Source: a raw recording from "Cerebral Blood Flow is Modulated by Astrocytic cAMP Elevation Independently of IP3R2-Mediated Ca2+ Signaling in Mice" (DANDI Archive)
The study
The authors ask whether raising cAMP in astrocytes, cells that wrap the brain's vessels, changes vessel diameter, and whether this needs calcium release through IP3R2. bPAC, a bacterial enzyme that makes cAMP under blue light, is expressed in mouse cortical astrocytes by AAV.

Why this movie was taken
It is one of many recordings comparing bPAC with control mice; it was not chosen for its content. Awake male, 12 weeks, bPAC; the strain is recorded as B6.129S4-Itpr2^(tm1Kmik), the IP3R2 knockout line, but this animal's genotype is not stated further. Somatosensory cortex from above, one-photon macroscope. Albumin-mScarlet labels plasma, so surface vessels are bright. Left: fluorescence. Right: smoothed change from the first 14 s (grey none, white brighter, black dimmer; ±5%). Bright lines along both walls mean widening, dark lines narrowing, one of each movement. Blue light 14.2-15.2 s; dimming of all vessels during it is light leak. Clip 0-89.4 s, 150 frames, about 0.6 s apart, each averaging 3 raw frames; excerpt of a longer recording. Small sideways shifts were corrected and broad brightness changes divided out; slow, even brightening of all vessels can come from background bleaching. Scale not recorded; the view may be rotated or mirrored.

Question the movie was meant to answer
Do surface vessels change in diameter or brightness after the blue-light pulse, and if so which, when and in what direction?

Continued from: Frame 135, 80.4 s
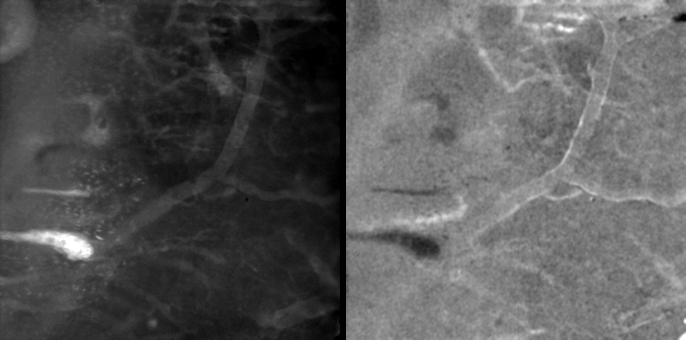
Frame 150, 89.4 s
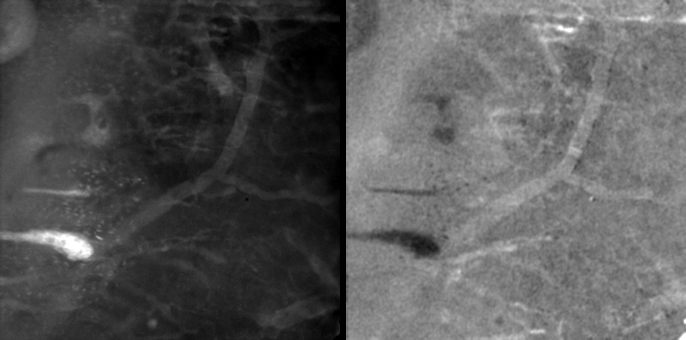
The trunk pulses once more and then ends the clip at its baseline width, holding somewhat more label. It is about 6-8% wider at 81.0-81.6 s and again 8-9% at 84.0 s, with one strong wall line and a weaker partner, and the side branch stays bright; by 85.2 s these lines have largely gone, too fast for smooth muscle alone. Some edges return with the side branch at 87.6 s, but by 89.4 s the width is within about 1% of baseline and only brightness across the trunk remains, about 1% above its start after a slow climb. Mild venous filling could cause this, but bleaching is likely, since vessels in control mice brighten evenly by up to a similar amount over the same time. A short band across the trunk near the fork, seen already at 61-64 s, returns from 86.4 s and probably marks a fine overlying vessel or a depth shift.

The thin network empties. The curved vessel beside the lower trunk clears from its hook end first, as if plasma-rich blood moves away from the hook, the loop arm fades by 81.6 s, and the crossing vessel returns to its dim resting state. A fine vessel leaving the lower end of the trunk, distinct from the forked one, is faintly bright, as it was at about 45 and 63 s; the slow rise in label or bleaching could explain it.

No sustained cAMP-driven change is established 75 s after light onset, and brief widening episodes also occur in a control mouse.

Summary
Pial arterioles set cortical blood supply through their smooth muscle, and veins drain it; astrocytes can signal to these vessels, here with bPAC raising cAMP. Plasma albumin-mScarlet outlines the lumen, so red-cell-rich blood looks darker. Before the light at 14.2 s, the thin crossing vessel and its neighbours had already filled with plasma-rich blood and cleared, at 0-1.2 and 8.4-10.2 s, while the trunk stayed within about 4% of its mean width. Afterwards the forked trunk, of uncertain type, widened, first by about 5% at 15.0 s and then by up to 12-16% at 18.6 and 24.6-25.8 s. It averaged about 9-10% wider from 18.6 to 26.4 s, with its side branch, and was back to baseline at 27.6 s. Shorter episodes of about 7-12% came at 46.8-47.4, 51.6, 56.4-57, 61.2, 66.6-67.2, 69-71.4, 78 and 84 s. Both walls move apart, so this is not displacement alone, although the brain also shifted; the abrupt reversals suggest passive filling of a compliant vessel, probably with body movement. The thin, possibly dural network filled again at about 16-18, 20-21, 27-31, 32-33, 48-50, 52-55, 65-70 and 73-80 s, probably as red cells were redistributed. By 89.4 s the trunk was at baseline width and about 1% brighter.

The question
The movie answers this partly. After the pulse the trunk and side branch widen, most strongly and for longest at about 17-26 s, roughly 3-12 s after light onset, in pulses; this is the largest change of the clip. It then ends, and nothing stays wider or narrower through the clip. The first seconds need not involve bPAC: one of two control mice also widened by about 4-9% right after the pulse, with tissue movement, and again by about 10% later without light, while the other did not. The later part, to 26 s, had no match in either control, but neither was it consistent in the other bPAC recordings, so a cAMP contribution is possible and unproven. Thin vessels brighten and darken in both directions as they did before the light, so they show no clear response. Even trunk brightening is probably bleaching or mild filling, as controls show some too. One pulse in one animal of unconfirmed genotype cannot show bPAC or IP3R2 dependence.

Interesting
1. The tortuous thin vessel fills and clears from its swollen end first (9, 53-55, 65-67 and 78-80 s), and loop arms often turn dark behind the plasma (9.6-10.2, 17.4, 21.0, 29.4-30.0, 49.8 and 55.2 s). Red-cell-poor plasma probably enters by a preferred route, followed by red-cell-rich blood. I am fairly confident in the redistribution, since it precedes the light, and less in the dural location. Two-photon imaging with labelled red cells would give depth, flow direction and haematocrit.

2. The trunk can gain or lose about 10% of its width within about 1 s, independently of the thin network's filling. This is fast for smooth muscle but plausible for a vein under changing pressure. I am confident of the width change, unsure of the cause. Tracking locomotion, breathing and pupil with line scans of diameter and flow direction would tell vein from arteriole and pressure from muscle.

3. The post-light widening lasts about 9-10 s here but only a few seconds in the control that responded. A startle followed by fidgeting, or cAMP prolonging a startle response, could both do this; confidence is low. Repeated pulses in bPAC and control mice, sorted by whether the animal moved, would test it.

